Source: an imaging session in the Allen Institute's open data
# Inhibitory cells in a resting mouse's visual cortex pulse at a tempo set by the stimulus

When the mouse in this session stood still and a striped pattern drifted across the screen, the inhibitory neurons of its primary visual cortex often began to pulse together, four to six times a second. The pattern did not contain that beat, yet it set the tempo: higher contrast and, up to a limit, faster drift made the pulsing faster. The rhythm needed both the stimulus and the stillness. A grey screen hardly ever produced it, and it collapsed as the mouse began to move.

Beneath the pulsing lay a second surprise. Within two seconds, strong patterns lowered the activity of about three quarters of these inhibitory cells, and only about one in six stayed driven.

## The cells and the experiment

Cortical inhibition comes from several families of neurons. Parvalbumin (PV) cells inhibit the cell bodies of excitatory neurons, and somatostatin (SST) cells inhibit their dendrites. VIP cells mainly inhibit other inhibitory cells. Near the surface, Lamp5 cells, which include neurogliaform cells, supply slow and diffuse inhibition. Because the families inhibit one another, a stimulus or a change in arousal can raise one kind of inhibition while lowering another.

This seven-month-old female mouse expressed the fast calcium indicator jGCaMP8s in inhibitory neurons of all families. Two fields, each 400 µm wide, were imaged together for an hour in the Allen Institute's Learning mFISH project. One held 66 cells at a depth of 90 µm, near the border of layers 1 and 2. The other held 63 cells at 330 µm, around the border of layers 3 and 4. The layers are estimated from depth, and no cell's family is known. Each field was sampled 43 times a second, fast enough to follow single cycles of the rhythm.

The mouse was free to run on a disc and had no task. It saw 1,094 drifting gratings in eight directions, each lasting two seconds and followed by one second of grey. In two blocks contrast varied from 5% to 80% at a drift rate of 1 Hz, meaning one stripe cycle per second. In two others drift varied from 1 to 15 Hz at 80% contrast. Six minutes of grey screen divided the session. The mouse ran fast for the first few minutes and then walked in occasional bouts at about 6 cm/s; both count as running here.

The stored stimulus times ran 20 seconds ahead of the cells' responses in all four blocks and were shifted to match. Contrast and drift labels were reconstructed from the protocol and the orderly pattern of responses. Activity is given in "points", percentage points of fluorescence change relative to a cell's baseline (ΔF/F).

## Gratings start a rhythm, but only at rest

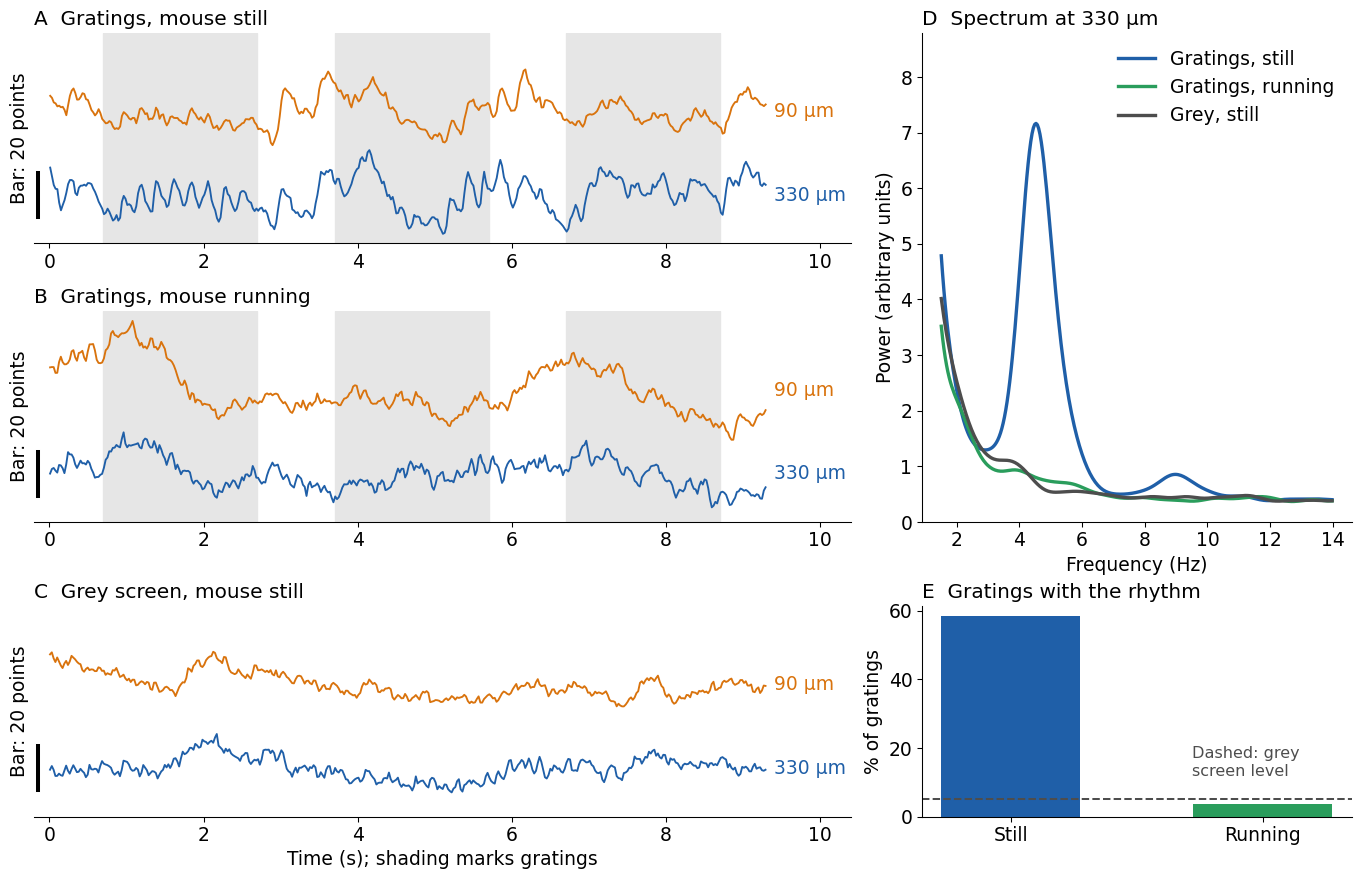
In the still mouse, a grating gave the deep population a brief rise, a sharp dip about 0.2 seconds after onset, and a rebound. Often the dip and rebound repeated until the grating ended, clearly enough to see in the population average on a single trial (A). A trial is called rhythmic here if the deep cells' peak power between 3.3 and 7 Hz exceeded that in 95% of still, grey-screen periods.

By that standard, 59% of 738 still trials were rhythmic, against 4% of 289 running trials, which is about the grey-screen level (D, E). Even walking below 5 cm/s cut the figure to 11%. None of 17 still trials in which the grating was omitted was rhythmic. A faint stimulus was enough: 5% contrast produced the rhythm on 54% of still trials, and 40% contrast on 89%.

Still trials fell into two overlapping groups, one with power near the grey-screen level and one with about eleven times as much. Once the stimulus was accounted for, one trial's outcome did not predict the next (correlation 0.00). The circuit behaves as though rest permits the rhythm and each grating has a fresh chance of igniting it.

The pulsing was widespread. Of 129 cells, 127 kept time with distant deep cells more closely than shuffled trials allowed. The population swung by about 10 points from trough to peak at 330 µm and 5 points at 90 µm. Some of this signal comes from the neuropil, the surrounding mesh of labelled axons and dendrites, which also pulsed. In 112 cells the cell body pulsed significantly more than its surroundings, but the median margin across cells was only 36% at 90 µm and 14% at 330 µm. The rhythm of the inhibitory network is therefore more certain than the participation of any one dim cell. Brain movement is an unlikely source, since it should brighten some cells while dimming others and should worsen with running.

Similar rhythms are known from electrical recordings in mouse visual cortex. Einstein and colleagues (2017) described visually evoked 3–5 Hz swings in membrane potential, and Nestvogel and McCormick (2022) tied such activity to the loop between thalamus and cortex. Gao, Lim and Chubykin (2021) found 5 Hz oscillations to familiar stimuli and modelled them with recurrent cortical connections. Some earlier work found the rhythm even during movement or high arousal, so its near abolition here is notable. Since inhibitory cells here fell and rose together, the troughs probably reflect a shared loss of excitation. The pulsing of a few unseen inhibitory cells in opposite phase cannot be excluded.

## Contrast and drift rate set the tempo

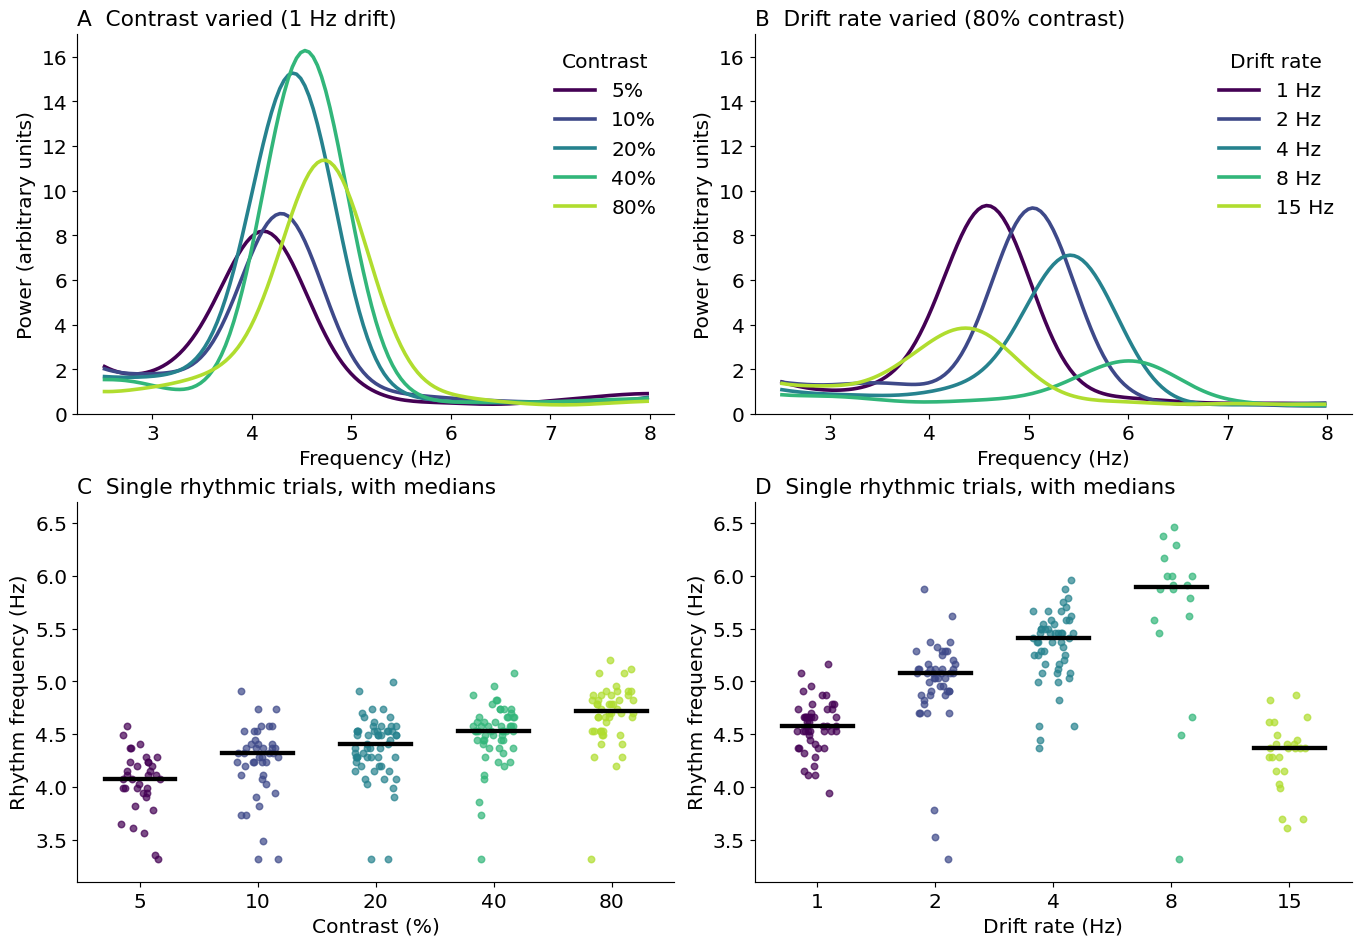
The rhythm sped up with every doubling of contrast. Its median frequency was 4.1, 4.3, 4.4, 4.5 and 4.7 Hz from 5% to 80% contrast, although the grating always drifted at 1 Hz (C). Drift rate had a larger effect. Gratings drifting at 1, 2, 4 and 8 Hz produced rhythms of 4.6, 5.1, 5.4 and 5.9 Hz (D). For a given contrast and drift, the middle half of trials typically lay within a band only 0.3 Hz wide.

The cells were not simply following the stripes. A 4 Hz grating, close to the circuit's own range, failed to pull the rhythm to 4 Hz and instead pushed it above 5 Hz. The medians repeated to within about 0.2 Hz between the two halves of the session. The same peaks appeared when all still trials were averaged without selecting rhythmic ones (A, B). Direction mattered slightly too: along one axis of motion, the rhythm was about 0.3 Hz slower than along the other three.

The trend broke at the fastest drift. At 15 Hz the rhythm fell back to 4.4 Hz, about the tempo produced by a slow grating of 10–20% contrast. Fast gratings also sustained it less often, on 23% of still trials at 8 Hz and 32% at 15 Hz, compared with about 60% at slower rates.

A plausible mechanism is an oscillator that fires, falls silent and recovers sooner when its input is stronger. On this guess, tempo reports the strength of incoming visual drive, and 15 Hz is too fast to drive the oscillator well, although such gratings still suppressed the recorded cells strongly. That drive cannot be the average activity of these cells, which was lowest in the deep field at 8 Hz, when the rhythm was fastest. The pace may be set in the thalamus or among excitatory neurons, neither of which was observed.

## Strong gratings suppress most inhibitory cells

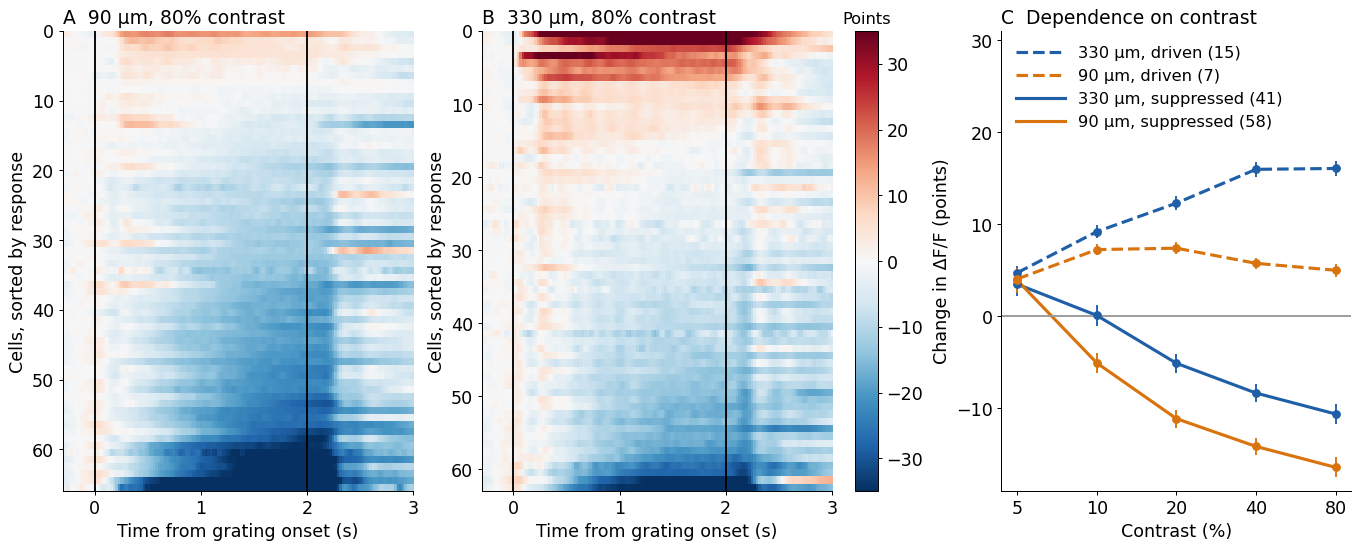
One might expect a strong stimulus to recruit inhibition broadly. Instead, during the second half of an 80% contrast, 1 Hz grating, 58 of 66 superficial cells and 41 of 63 deep cells were significantly less active than just before it. Only 7 superficial and 15 deep cells were more active (A, B). Deep suppression was slow to develop: in the first half second, 27 deep cells were excited and only 8 suppressed.

Suppression grew steadily with contrast (C). The suppressed superficial cells fell by 5 points at 10% contrast and 16 points at 80%. Their deep counterparts were unchanged at 10% and fell by 11 points at 80%, or by about 20 when drift reached 8 or 15 Hz. Both began to recover about a quarter of a second after the grating ended. The small rise at 5% contrast may be nothing more than continued recovery from the preceding grating.

The decline was more than the decay of a response to the grey interval, because 89 of the 99 suppressed cells sank below their resting level during the long grey period. It appeared in still and running trials alike. It was present in raw fluorescence, and it survived in 88 cells when the whole neuropil signal was subtracted.

The driven deep cells did the opposite, rising from 5 points at the lowest contrast to 16 at 40% and 80%. As a group they favoured slow motion, responding with 14 points at 1 Hz and about 1 point at 8 and 15 Hz, although a few responded at every rate. Driven cells ranged from sharply tuned to untuned. On held-out trials, the median cell's response at right angles to its best direction was 61% of its best response.

Millman and colleagues (2020) showed that high contrast suppresses VIP cells while SST cells have the complementary preference. Bugeon and colleagues (2022) found that gratings suppress cells of the Sncg family and some Lamp5 and VIP cells. A reasonable guess is that the driven minority includes SST cells, which inhibit the superficial majority. That account is less comfortable at 330 µm, where PV and SST cells should be common; in the Bugeon study, those that responded were almost always excited. Their gratings lasted only half a second, however, a span over which excitation prevailed in the deep field here too. Longer ones may withdraw local excitation through adaptation or surround suppression, and the dimming neuropil may inflate the deep count.

## The rhythm does not erase orientation

A beat shared by nearly all cells might be expected to drown out their differences. It did not. For gratings of at least 20% contrast drifting at up to 4 Hz, the cells' changes from the preceding grey identified which of four orientations was shown on 91% of held-out trials, where shuffled labels gave 25%. Accuracy was 97% on rhythmic still trials, 86% on other still trials and 85% during running. The advantage of rhythmic trials remained, at about 12 percentage points, when identical gratings were compared. Activity levels were more informative than changes, giving 99%, 97% and 92%, and with them the advantage was clear only in smaller sets of cells. Even the suppressed cells' changes alone gave 80%, so their suppression carries information about the stimulus.

The benefit was limited. Identifying which of eight directions was shown was no better with the rhythm than without it (64% against 63%). Nor does the result show that the rhythm sharpens vision. Rhythmic trials may simply be those with the steadiest eyes and the least fidgeting. It agrees only in part with Gao and colleagues, who found that experience raised both orientation and direction selectivity as the cortex began to oscillate.

## Running divides the inhibitory cells

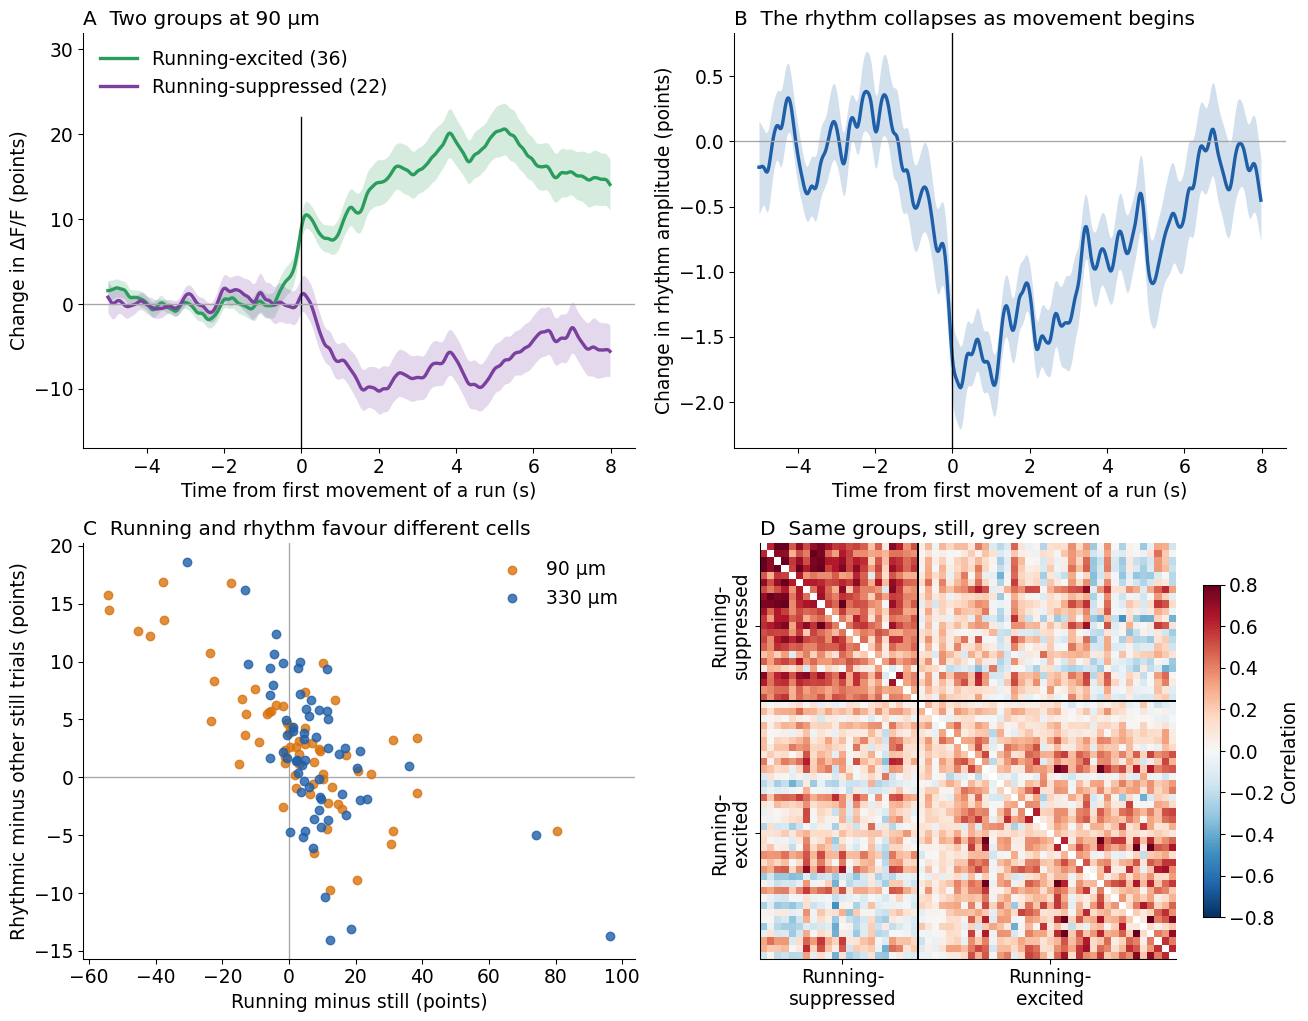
Running did not simply turn inhibition up. At 90 µm it raised the activity of 36 cells, by a median of 11 points, and lowered that of 22, by a median of 16 points (A). At 330 µm it raised 45 cells and lowered 10, or 36 and 19 with the brightening neuropil wholly subtracted. These counts leave out the opening sprint, and chance would yield about three modulated cells per field. The effects formed a graded range, but each cell's place in it was stable, with correlations of 0.98 and 0.96 at the two depths between the halves of the session.

The running-suppressed superficial cells sank further as a bout went on. While the mouse kept moving, they were 15 points below their resting level in the first eight seconds and 33 points below after half a minute, though few bouts lasted that long. The figure's shallower average includes bouts that soon ended. A shadow from dilating blood vessels is an unlikely cause. The neuropil around these cells did not dim, and nearest neighbours were no more alike than chance.

The cells that running suppressed were the ones the rhythm favoured (C). All 32 were more active on rhythmic trials than on other still trials with the same grating. Running-excited cells showed no consistent difference. Across cells, the effects of running and of the rhythm were opposed, with rank correlations of −0.72 at 90 µm and −0.55 at 330 µm. The opposition held when the two effects were measured in different halves of the session.

This division cut across the visual one. In the superficial field, strong gratings suppressed 34 of the 36 running-excited cells and 19 of the 22 running-suppressed cells. Contrast thus lowers both groups, while behavioural state decides which of them dominates.

Bugeon and colleagues found a similar ordering among molecularly identified interneurons, from subtypes active in resting, oscillating states to subtypes active during running. It tracked their expression of inhibitory and excitatory acetylcholine receptors. Acetylcholine released with movement could therefore explain both signs seen here. Their work suggests particular neurogliaform and layer 1 VIP subtypes as candidates for the superficial rest-preferring cells, but this session cannot test that.

## The rhythm collapses as the mouse starts to move

The mouse began running 38 times after at least five seconds of rest, in 12 cases after a small twitch of the disc. In the half second after the first movement, twitch or step, the rhythm's amplitude was 1.8 points lower than a few seconds earlier, after allowing for the stimulus (B). Up to half of that fall was already present in the last half second of stillness; the earlier decline was not significant. The later recovery in the figure partly reflects short bouts coming to an end.

Mean activity rose as the rhythm fell. The deep cells were 3 points above their resting level in the last half second of stillness and 9 above it in the first half second of movement. A weaker sign came earlier: only 41% of 54 still trials that ended within three seconds of a movement were rhythmic, against 61% of those further from one. Rising arousal may reach the visual circuit before the legs move, although whisking or a change of posture could have come earlier still.

## The two groups persist without a stimulus

On the grey screen, with the mouse still, the rhythm all but disappeared and the slower organisation remained (D). Superficial running-suppressed cells fluctuated together, with a mean pairwise correlation of 0.43. Running-excited cells did so at 0.24, while pairs drawn from opposite groups reached only 0.09. None of 2,000 random regroupings separated the cells so well. The deep cells showed a weaker version of the same division. Because these groups appear while the disc is motionless, they are unlikely to be products of the brain shifting during running.

Pairs that fluctuated together on the grey screen also varied together across repeats of a grating. The two patterns of pairwise correlation matched at 0.69 superficially and 0.51 in the deep field, and almost as well for cells more than 100 µm apart. Similarity of stimulus preference matched the grey-screen pattern less well, at about 0.3. These cells seem to be grouped more by shared state inputs than by what they see, though pupil size was not available to confirm a role for arousal.

## What one session can say

In this mouse, contrast set how far most inhibitory cells were suppressed, and behavioural state set which of them were most active. Stimulus and state together determined whether the network pulsed, and the stimulus set how fast. These are calcium signals from one animal, and they do not measure the inhibition that excitatory cells received. Whether the strong rhythm reflects earlier experience of gratings is also unknown. The clearest prediction is that, in a resting mouse, the visual thalamus or the excitatory cells of this cortex should show the same climb from about 4 to 6 Hz as contrast rises and drift quickens to 8 Hz.

